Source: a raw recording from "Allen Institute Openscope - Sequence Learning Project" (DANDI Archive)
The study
Head-fixed mice on a running wheel passively watched three 2 s natural movie clips (A, B, C), in random order with grey screen before and after training on fixed A-B-C. Multi-plane two-photon imaging of four visual areas asks whether cortical neurons come to predict a learned sequence, and whether this is common to several areas.

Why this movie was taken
One of many recordings, not chosen for its content. It is a random-order session after 3 training sessions, 57 min in: awake female mouse 688425, 149 days old (Cux2-CreERT2;Camk2a-tTA;Ai93), anteromedial visual cortex (AM), 275 µm deep. GCaMP6f in upper-layer excitatory neurons brightens when a cell fires. Left: fluorescence. Right: same field, increase over each pixel's clip median (dF/F, 0 to +94%). Pixels 1.19 µm; 142 frames, about 0.42 s apart, 0-59.32 s, each averaging 4 raw frames, so brief events are blurred. Motion-corrected by the authors, cropped, shrunk, smoothed; flickering speckle is noise. Onsets (s): C -1.2, B 0.8, B 2.8, C 4.8, B 6.8, B 8.8, grey 10.8, B 12.8, grey 14.8, grey 16.8, A 18.8, B 20.8, B 22.8, B 24.8, A 26.8, grey 28.8, C 30.8, C 32.8, A 34.8, C 36.8, grey 38.8, A 40.8, grey 42.8, B 44.8, C 46.8, B 48.8, A 50.8, B 52.8, C 54.8, B 56.8, C 58.8. Running: 3 s means of 7-22 cm/s.

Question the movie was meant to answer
Which cells, if any, change in brightness, when, and is there any relation to clips, grey screen or running?

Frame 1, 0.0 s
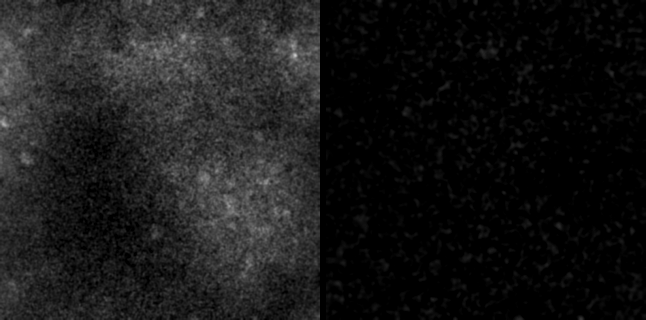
These are excitatory neurons of anteromedial visual cortex, 275 µm down, probably in lower layer 2/3 or near layer 4, embedded in a felt of their own and their neighbours' dendrites and axons. AM is a higher visual area; in other work it receives input from primary visual cortex and thalamus, and running can change its responses. When one of these cells fires, calcium enters through voltage-gated channels, binds GCaMP6f and brightens the cell within tens to hundreds of milliseconds, then fades over roughly a second as calcium is pumped out. Upper-layer cells typically fire sparsely, so few should be active at once. The experiment asks whether they respond to particular clips, and whether training on A-B-C leaves a trace of prediction when the order is random.

Clip C has been on for 1.2 s, yet the population is quiet: the dF/F map holds only scattered speckle, with no convincing cell-sized rise. A few small somata stand out at resting fluorescence against diffuse neuropil, which reports indicator content and baseline calcium rather than a firing event. The broad dim zone is probably the shadow of an overlying blood vessel, so silence there is weaker evidence of inactivity.

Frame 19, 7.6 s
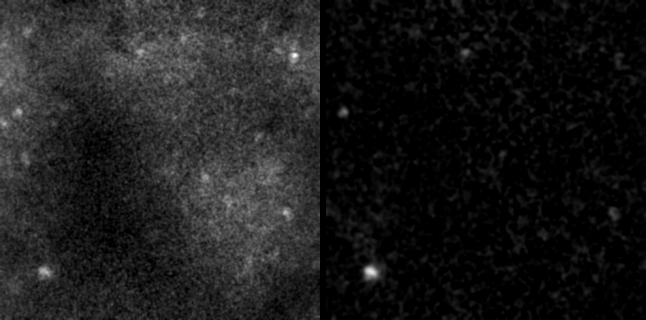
The neurons now fire sparsely, but not only in turn. At 1.7 s, 0.9 s into clip B, a soma near one edge becomes the brightest in the field while two other somata flash at the upper edge. The first stays bright from 1.3 to 2.5 s, a sustained rise probably built by a burst or repeated spikes, since one spike's signal would fade sooner. By 3.8 s, 1.0 s into the next B, it has largely faded, but one of the two upper-edge somata fires again at almost the same point of the clip, a possible B response.

At 5.0 s, just after C began, a thin curved process lights up with a patch of neuropil, then fades by 6.3 s. It is probably a dendrite carrying back-propagating spikes or a local dendritic event from a cell outside this plane, though an axon is possible.

At 7.6 s, 0.8 s into B, a neuron at the edge of the dim zone responds strongly and about three others weakly, so strong firing is detectable there. That neuron was not visibly active at similar points in the two earlier Bs, and the upper-edge soma that fired in both is quiet now, so B alone does not reliably drive either. Variable drive, running state or spontaneous firing could explain this; three repeats cannot separate them.

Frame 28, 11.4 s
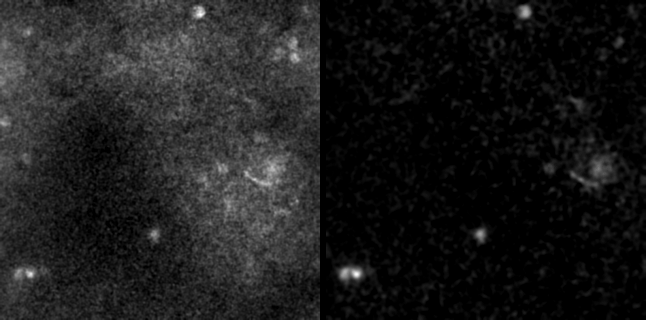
Activity passes between neurons, and some of it outlasts the clip. The cell that fired strongly at 7.6 s fades by 9.3 s, as calcium is pumped out. At 9.7 s, 0.9 s into the next B, the edge soma that led the first B fires again at the same point of the clip, although it missed the B at 6.8 s. By 10.1 s an adjacent soma has overtaken it, and one at the margin of the dim zone is bright too. The adjacent pair dims quickly, while the marginal soma is still fading at 11.4 s, so its glow under grey is probably residual calcium.

Grey does not silence the tissue. A neighbour of the 7.6 s cell is bright at 10.9 s, too close to the 10.8 s switch to say which stimulus drove it. By 11.4 s another adjacent cell and a distant soma have joined in, so nearby neurons fire at different times.

The curved process and its neuropil patch light again at 9.3 s and 11.4 s, soon after B and grey began, as they did after C. That argues against clip preference and hints at a transition response, though spontaneous or running-related input remains possible.

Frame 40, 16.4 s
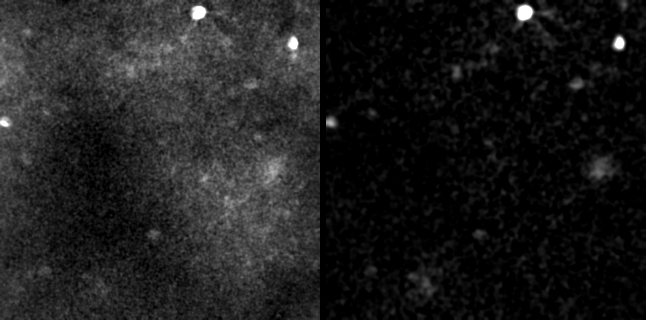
The population fires more strongly under grey than during the intervening clip B, so strong activity here does not require a movie. The curved process and its patch are brightest at 11.8 s, 1.0 s into grey. A soma beside them is rising by then, peaks at 12.2-12.6 s and fades by about 14 s, so its glow in B is probably mostly residual calcium. B brings only weaker rises, among them the soma that overtook its neighbour late in the previous B, again 1.1 s into the clip. By 14.7 s the field is almost silent.

Grey returns at 14.8 s. A soma beside the edge soma of the first B is already intensely active at 15.1 s, 0.3 s into grey, and stays so. The distant soma that glowed at 11.4 s rises again from 15.1 s and flares by 16.4 s, with faint processes radiating from it, probably dendrites loaded by back-propagating spikes. It has now started soon after both grey onsets and not during the B between, a first hint of a response to grey or clip offset, though running-related or spontaneous bursting could also explain it.

The patch relights at 15.1 s and the curved process joins it at 15.6 s, which suggests related sources. Neither relit clearly after B's onset, which weakens a general transition response.

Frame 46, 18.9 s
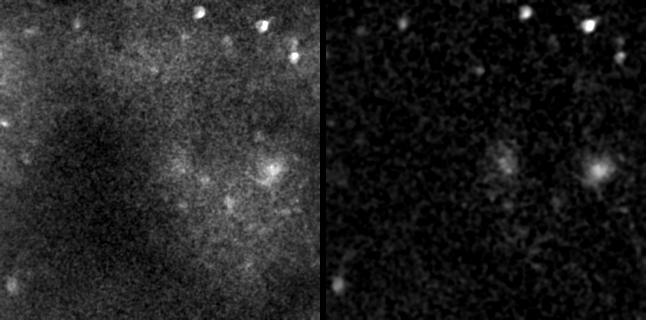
The neurons keep firing through the second grey period without needing a visible change on the screen. The grey-to-grey boundary at 16.8 s is not a new picture, yet a soma at the edge beside the dim zone is intense then, a small central soma appears, and a diffuse patch beside that small soma rises by 17.2 s. Internal or running-related drive, or spontaneous firing, are likelier causes than a visual transition.

The two cells strongly active at 16.4 s part ways. The one with radiating processes stays intense to about 18.1 s, probably through repeated spiking, then fades, while the other weakens and is almost gone by 18.5 s. As they wane, another soma near the same edge flares at 18.5 s, just before A.

The patch beside the curved process, glowing since 15.1 s, intensifies from 18.1 s, this time with the process only faint. Both patches are wider than a soma, so they probably report neuropil or a cell just out of focus, and here the patch can be strong with little signal in the process. A few somata are newly bright at 18.9 s, including a close neighbour of the faded cell, but only 0.1 s into A, too early to credit the clip.

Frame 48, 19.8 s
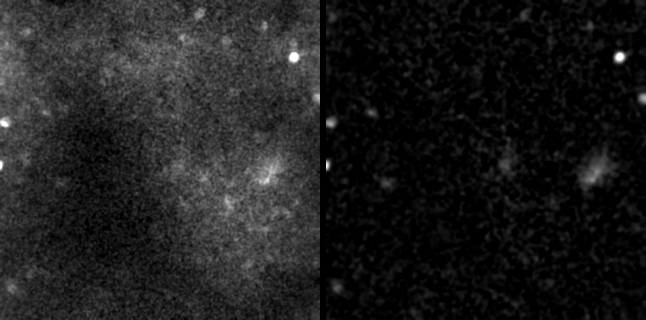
The active set of neurons turns over as clip A, shown here for the first time in the movie, gets under way. The two somata brightest at 18.9 s are much dimmer by 19.4 s. One is ending an episode that began under grey at 15.1 s, whereas the other rose only at 18.5 s and so probably fired a brief burst. A nearby soma, only moderately raised at 18.9 s, instead becomes the strongest in the field at 19.4 s and stays bright at 19.8 s, probably through further spikes. It is the edge soma that fired 0.9 s into two earlier B clips, so it is not special to A.

Two somata at the edge beside the dim zone are also bright at 19.4 s. One had fired repeatedly under grey since 16.4 s; the other is new, and another joins at the opposite edge by 19.8 s. A weak soma inside the dim zone and one near the curved process also rise by 19.4 s, by about 20-30%. The new cells are the fairer candidates for a response to A, but one presentation cannot exclude spontaneous or running-related firing.

Both diffuse patches weaken. The stronger becomes elongated toward the curved process by 19.8 s, favouring a tangle of dendrites or axons, or a second source at its edge, over one blurred soma.

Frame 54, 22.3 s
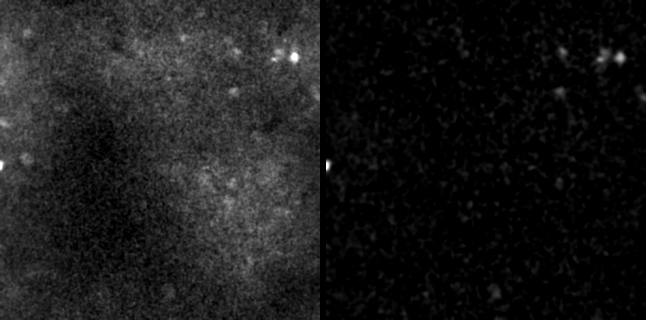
Neurons active in clip A fire again during B, which weakens the case for A selectivity. The strongest soma at 19.8 s fades to a weak glow by 20.6 s, then reignites at 21.0 s, about 0.2 s into B. It is most intense around 21.5 s and is declining by 22.3 s, so this is a second burst rather than residual calcium, and the third B to recruit this cell. The new edge soma beside the dim zone likewise is nearly dark by 20.6 s and bright again by 21.9 s. Both could respond to features shared by the clips, but running-related or spontaneous bursting remains possible.

Both diffuse patches fade away, and a compact soma emerges at the edge of the stronger one. It is already rising at 20.6 s, before B, flares at 21.0 s and dims sharply by 21.5 s, suggesting a brief burst. Because it rises as the patch fades, the two are probably different sources.

Other somata fire briefly in turn. A small one flares at 20.2 s, 1.4 s into A, and dims by 21.0 s. By 22.3 s, 1.5 s into B, a cluster beside the reignited soma joins in, including the neighbour that rose late in two earlier Bs, so a late-B response in that cell is possible.

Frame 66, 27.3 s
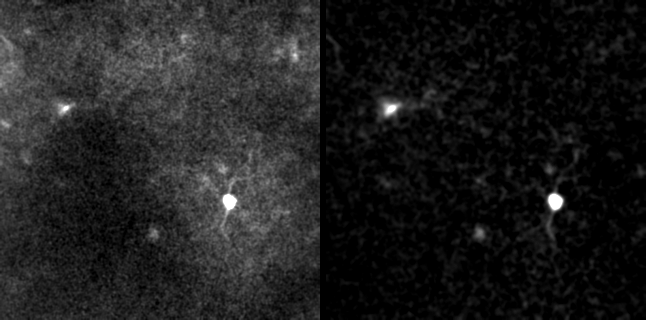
Clip B draws a changing cast, but a few neurons now return at the same point of it. Early in the second of three consecutive Bs (23.1 s), an upper soma, one in the dim zone and two near its edge are raised; most are quiet by 24.0 s. Then a close neighbour of the reignited soma brightens at 24.0 s, 1.2 s into B, dims by 24.8 s and fires again from 25.7 s in the third B, joined by an adjacent cell at 26.5 s. It also rose late in Bs at 10.1, 13.9 and 22.3 s, and in no A, C or grey so far, so it is a good candidate for content late in B, though it missed or barely answered the first three Bs. A soma at the dim zone's margin, strong in the third B, peaks at 26.1 s, 1.3 s in, as it did at 10.1 s; its glow at 27.3 s is probably residual calcium.

As A begins, a neuron not evident at 26.5 s is already rising at 26.9 s and is intense by 27.3 s, with two opposing processes, probably dendrites loaded by back-propagating spikes in a burst. An angular soma at the dim zone's upper margin also flares. Both are candidates for an A or B-to-A transition response, but spontaneous or running-related firing remains possible. The strongest neuron of the first A shows no clear rise yet, further weakening its case for A preference.

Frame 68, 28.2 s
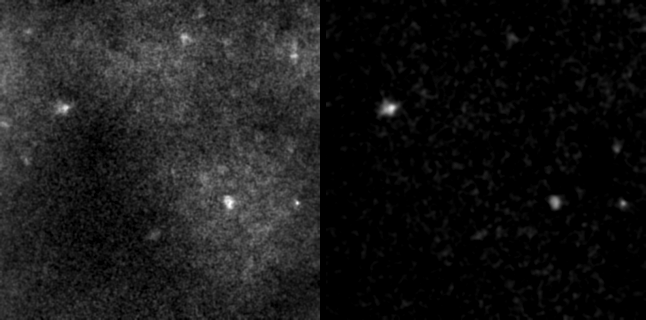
The neurons' response early in this second A is mostly a brief burst followed by calcium clearance, with little new recruitment. The intensely active neuron loses signal first in its two opposing processes, gone by 27.8 s while its soma is still very bright. The soma then drops sharply, to about 45% above baseline by 28.2 s, so it probably stopped firing early in the clip. In other neurons, thin dendrites clear calcium faster than the soma because they have more membrane per volume, though their weaker signal would also reach the noise sooner.

The angular soma beside the dim zone fades more slowly, consistent with a few further spikes or slower clearance. The cell active in the third B falls almost to baseline, supporting residual calcium there.

By 28.2 s, 1.4 s into A, two small spots rise weakly near one edge. One is the small soma that flared at 20.2 s, also 1.4 s into A, so it may respond to later content of this clip, though two matches could be chance. No strong new soma joins, so this A has not visibly recruited a lasting ensemble.

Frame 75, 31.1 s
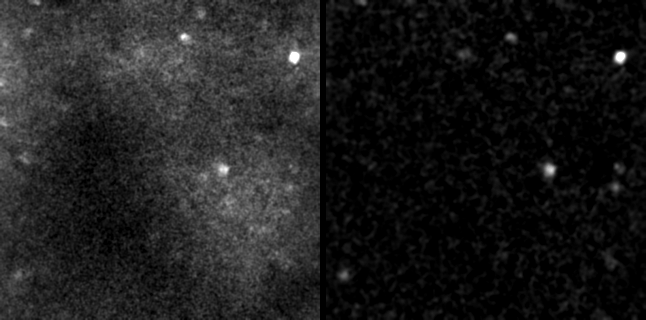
The neurons hand activity back to much of the set that fired under the earlier grey screens, as A gives way to grey. The angular soma beside the dim zone and the remnant of the two-process cell fade to near baseline by 29.4 s with no new rise, consistent with calcium clearance.

The upper soma that flared under both earlier grey periods lights again at 29.4 s, 0.6 s into this one. A soma beyond the dim zone, active at 11.4-12 s and weakly at 17 s under grey, rises with it from 29.0-29.4 s. By 29.9 s the soma beside the curved process, bright in the first grey period, is firing too, and it stays bright into C, probably through repeated spikes. None of these three flared in the clips between, except the last, in the third B. A grey or clip-offset response is therefore more likely than chance firing, although their staggered starts suggest shared internal or recurrent drive as well. A different soma, cut by the field's edge, is intense at 29.0 s, but it was already rising at 28.6 s, at or just before the switch.

Near C's onset, the edge soma of the first A and several Bs rises at 30.7 s, then becomes the strongest cell by 31.1 s. It therefore responds, if at all, to the start of any of these clips rather than to C alone.

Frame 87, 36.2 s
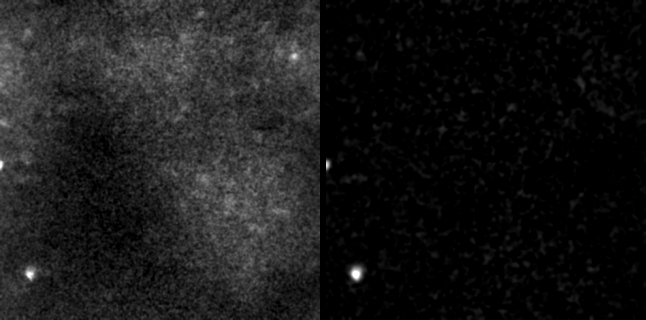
The neurons give the clearest hint so far of a repeatable response to a clip. At 31.5 s, 0.7 s into C, three somata above the curved process are raised, two of them weakly; all are quiet or nearly so by 32.8 s and return together at 33.7 s, 0.9 s into the next C. One of these also fired early in three Bs (7.6, 13.5 and 21.9 s), but the other two have been seen only in C. Two consecutive Cs cannot rule out rhythmic spontaneous or running-related bursting. The edge soma strongest at 31.1 s also flares again, by 33.2 s, and declines toward baseline by 36.2 s as calcium is cleared, but it has fired after A and B onsets too.

Other neurons differ. The cell firing since grey falls silent by 32.8 s. A different upper soma peaks at 34.5 s, late in the second C, as does a small one farther away that rose weakly late in the first; as the upper soma fades early in A, an adjacent one joins it.

By 36.2 s, 1.4 s into A, nearly all are quiet, while one soma beyond the dim zone fires intensely and another is bright at the field's edge. The two-process neuron of the previous A shows no more than a faint flicker, weakening its link to A.

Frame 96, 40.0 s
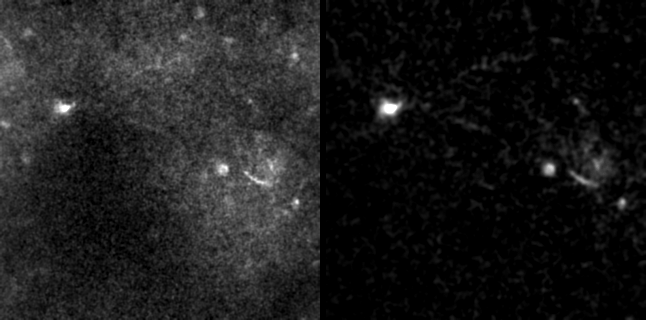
The neurons again fire more widely under grey than during the clip before it. The soma beyond the dim zone fades by 37.0 s, as calcium is cleared. Clip C brings two modest rises, at 37.4 and 37.9 s, but they matter: both are cells that answered the two previous Cs at the same point, 0.6-1.1 s in, and one of them has still fired only in C. The edge soma that flared in those Cs stays dark, so it is not tied to this clip.

The soma beside the curved process begins to rise at 38.7 s, just before grey, so grey cannot be its only trigger. By 39.5 s it is joined by several scattered somata, including a weak rise in the upper soma that fired in all three earlier grey periods. The upper ones fade by 40.0 s, while a soma at the dim zone's upper margin becomes intense, probably through a burst. It is in the same place as the angular cell of the second A, which argues against A preference.

The curved process and its patch brighten together again, the process faintly at 39.5 s and both strongly by 40.0 s. Their recurrence after clip offsets fits a grey or offset response, but their earlier activity during clips and the staggered starts leave running-related or spontaneous drive possible.

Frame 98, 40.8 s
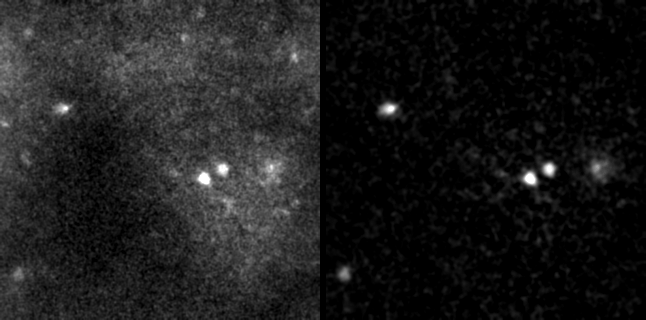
Two neighbouring neurons build up firing at the end of the grey period, before clip A could have driven them. The soma beside the curved process keeps brightening from 40.0 to 40.8 s, probably through repeated spikes. An adjacent soma, not evident at 40.0 s, rises weakly at 40.4 s and is the strongest in the field by 40.8 s, just as A begins. Their staggered starts could reflect shared local drive or coincidence. At 40.8 s the soma beyond the dim zone that fired in all three earlier grey periods also lights, so it probably belongs to this grey-related activity rather than to A, although the timing alone cannot tell.

The curved process stays bright to 40.4 s and is gone by 40.8 s, while its patch peaks at 40.4 s around a brighter core and lingers. A thin dendrite clearing calcium faster than a slightly out-of-focus soma would fit one cell, but separate sources remain possible.

The intense soma at the dim zone's margin declines gradually, consistent with its burst ending and calcium being cleared.

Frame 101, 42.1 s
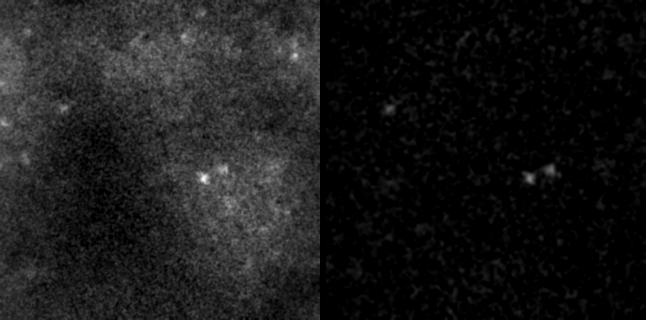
The neurons fall almost silent during this fourth clip A, and what glow remains is mostly calcium being cleared from bursts that began under grey. Of the two neighbouring somata, one is already dimming at 41.2 s while the other, the strongest, holds its brightness until then, so it probably fired a little longer. Both drop by 41.7 s and are weak by 42.1 s. The soma at the dim zone's margin also fades steadily, and the diffuse patch is nearly gone by 41.7 s. The grey-active soma beyond the dim zone weakens at once and is lost by 42.1 s, so A does not sustain it.

The one fresh event is small. A weak soma inside the dim zone rises at 41.7 s, 0.9 s into A, by about a quarter of baseline, and is nearly gone by 42.1 s. It rose in the same place 0.5-1.0 s into the first two As, so it may respond to A, although it was absent in the third and may be under-recorded in the shadow.

Neither the two-process neuron nor the strongest cell of the first A clearly returns. This further weakens the case for a reliable strong A ensemble in this plane, though weak or single-spike responses could be missed.

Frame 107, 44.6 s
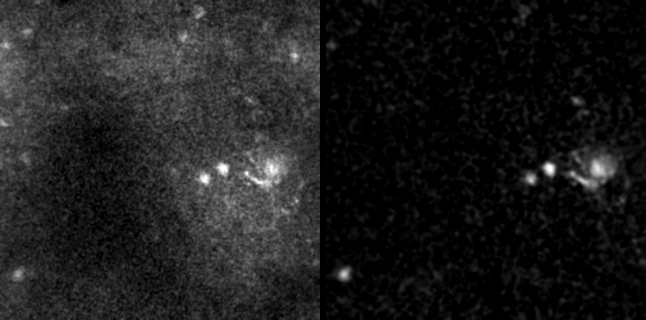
The neurons restart under grey with much of the set that fired in earlier grey periods, the best sign yet of a recurring group. After the field empties at 42.9 s, except for a brief flash at the upper edge, the upper soma that has fired in every grey period fires again from 43.3 s, 0.5 s into grey, and fades by 44.6 s. The soma beside the curved process rises at the same time, and its neighbour follows more weakly from 43.8 s. The first also led its neighbour before 40.8 s, which hints at shared drive or local coupling, though two repeats may be coincidence. The soma beyond the dim zone flares by 44.2 s, so it too has now lit in all five grey periods, which weakens its link to A.

The curved process and its patch reappear at 44.2 s and intensify by 44.6 s, with fine branches around a compact core. This is consistent with one slightly out-of-focus neuron bursting into its dendrites. They start about 1.4 s into grey, later than before, so for them a grey-related or internal state, perhaps running, fits better than a time-locked offset response. The upper soma is different: it has started within about 0.7 s of each grey onset, as an offset or grey-driven cell would. B has not yet begun.

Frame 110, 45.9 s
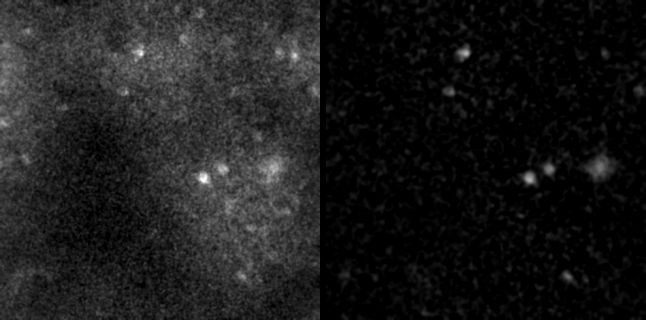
The neurons repeat the handover seen around the previous grey-to-clip switch, which strengthens the case for a recurring group. The soma beside the curved process is already dimming at 45.0 s, 0.2 s into B, while its neighbour becomes the strongest cell, holds to 45.4 s and weakens by 45.9 s. The same order preceded both A and B, and both neighbours were rising before B began, so clip identity is an unlikely cause. Shared drive, local coupling or a running-related state could order them, as could chance.

The curved process fades by 45.4 s, while its patch loses the bright core more slowly. This repeats the earlier decay and fits calcium clearing faster from a thin dendrite than from a blurred soma. The grey-active soma beyond the dim zone is also nearly dark by 45.9 s.

B's own candidates are few. An upper soma rises at 45.4 s and strengthens by 45.9 s, 1.1 s into B. It is one of the cells that fired in three Cs and in several Bs at about this point, so it may respond to features both clips share. Another upper soma and a distant lower one appear weakly at 45.9 s.

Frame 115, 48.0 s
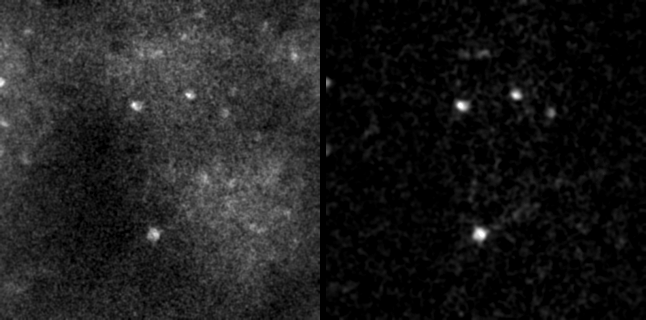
The neurons fall nearly silent late in B, then a partly familiar set fires in turn during C. The two neighbouring somata and the diffuse patch keep fading to near baseline by 47.1 s, so their glow in B was mostly calcium being cleared. B's upper soma dims by 46.3 s, suggesting only a brief burst.

The clearest repeat is a soma that peaks at 47.5 s, 0.7 s into C, and is fading by 48.0 s. It has now answered four Cs in a row at this point and fired in no A, B or grey, so it is the best C-selective cell so far, although it missed the first C at 4.8 s. The upper soma that responded in both B and C rises weakly with it.

A soma cut by the field's edge is intense at 47.1 s, 0.3 s into C, and fades by 48.0 s; it had brightened weakly early in two earlier Cs. A flash at 46.3 s during B came from a neighbour about 30 µm away.

At 47.5 s a soma at the dim zone's upper margin begins to rise, distinct from the angular cell. By 48.0 s another between it and the C-selective soma has joined, along with a strong one at the zone's lower margin. That one fired at a similar point, 1.3 s in, in two Bs. These staggered starts fit responses to different moments of the clip, with spontaneous or running-related firing still possible.

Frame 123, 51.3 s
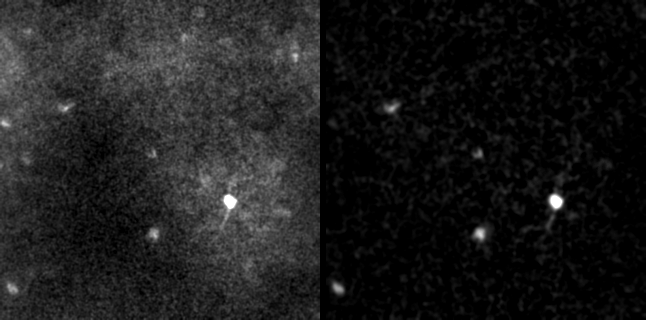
The neurons give the strongest single response to A so far. At 51.3 s, 0.5 s into A, a neuron silent at 50.9 s is the brightest in the field, with a process extending from its soma and a fainter one opposite, probably dendrites loaded by back-propagating spikes. It sits where the two-process neuron peaked at 27.3 s, also 0.5 s into an A preceded by B. The same soma rose only about 20% in the first A, after grey, and hardly at all in the As after C and after the later grey. A alone may thus drive it weakly and a preceding B more strongly, but two strong matches could be chance. The angular soma fires too, as in that A, but it also fired strongly under grey at 40.0 s, so it is not an A cell.

Clips C and B each end with repeat responders. A small soma that rose weakly at the end of three earlier Cs is bright at 48.4-48.8 s, as C gives way to B. The late-B soma returns with its adjacent cell at 50.1-50.5 s, 1.3-1.7 s into the clip. It has now fired late in six Bs and in no other stimulus.

The soma at the zone's lower margin peaks at 48.4 s, dims by 49.2 s, then re-fires during B, peaking about 50.1 s, 1.3 s in as in two earlier Bs, before fading into A. Spiking across C and B argues against strict selectivity.

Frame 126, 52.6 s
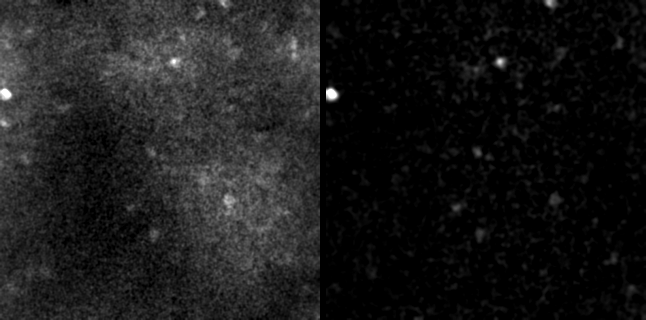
The neuron with two processes gives only a brief burst early in A, as in the earlier B-to-A switch, and activity then passes to other cells. Its soma drops sharply by 51.7 s, 0.9 s into A, with both processes already lost, and only a faint glow remains at 52.2 s. In the earlier A the soma was still very bright at a similar point, so this burst was probably shorter or ended sooner. The angular soma also fades faster than before and is nearly gone by 52.2 s. The match therefore lies in early recruitment more than in duration; both peaks reach the top of the map, so their strengths cannot be compared.

A soma at the edge beside the dim zone appears at 51.7 s, becomes intense by 52.2 s and stays so at 52.6 s, probably through repeated spikes. It was not seen in any earlier A. An upper soma fires and fades within this time while another builds and a third appears at the upper edge by 52.6 s. These late, staggered starts could follow later content in A, or reflect running-related or spontaneous firing.

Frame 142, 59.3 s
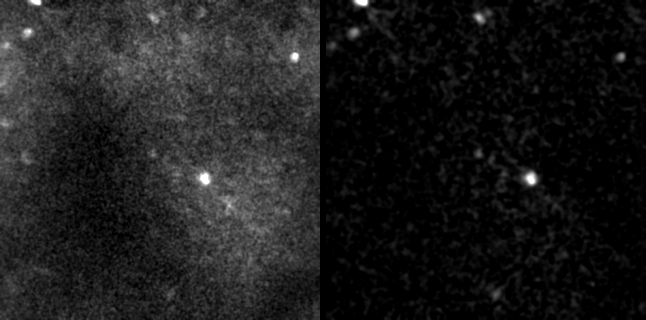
The neurons end the movie as they began, firing sparsely, with bursts that cross clip boundaries. The edge soma that was intense in A dims sharply by 53.9 s, then glows again to 55.1 s. A cell beside the dim zone takes over, rising at 53.0 s and intense from 53.4 to 55.1 s, across B into C, so it fires repeatedly. It is weak 1.2 s into C; the rise beside it at 57.2 s comes from a neighbour about 10 µm away.

An upper soma bright at 56.0 s in C stays bright into B, too long for one burst's residual calcium, then nearly fades by 58.9 s and brightens again at 59.3 s. The edge soma that fired after several A, B and C onsets fires once more from 57.2 s, 0.4 s into B, and declines into the last C.

The C-selective soma is dark in the C at 54.8 s, though one that fired 1.2 s into the previous C does so again, and the late-B soma is dark in the last two Bs. At 59.3 s, 0.5 s into C, two other somata are intense. One is the neighbour that trailed the soma beside the curved process under grey; the other is cut by the upper edge and fired at 29.0 s.

Overall, no cell answers every presentation, but a few prefer one stimulus: one soma four of six full Cs, one late in six of twelve Bs, and two somata all five grey periods. The mouse ran throughout, so running cannot be separated from spontaneous drive.

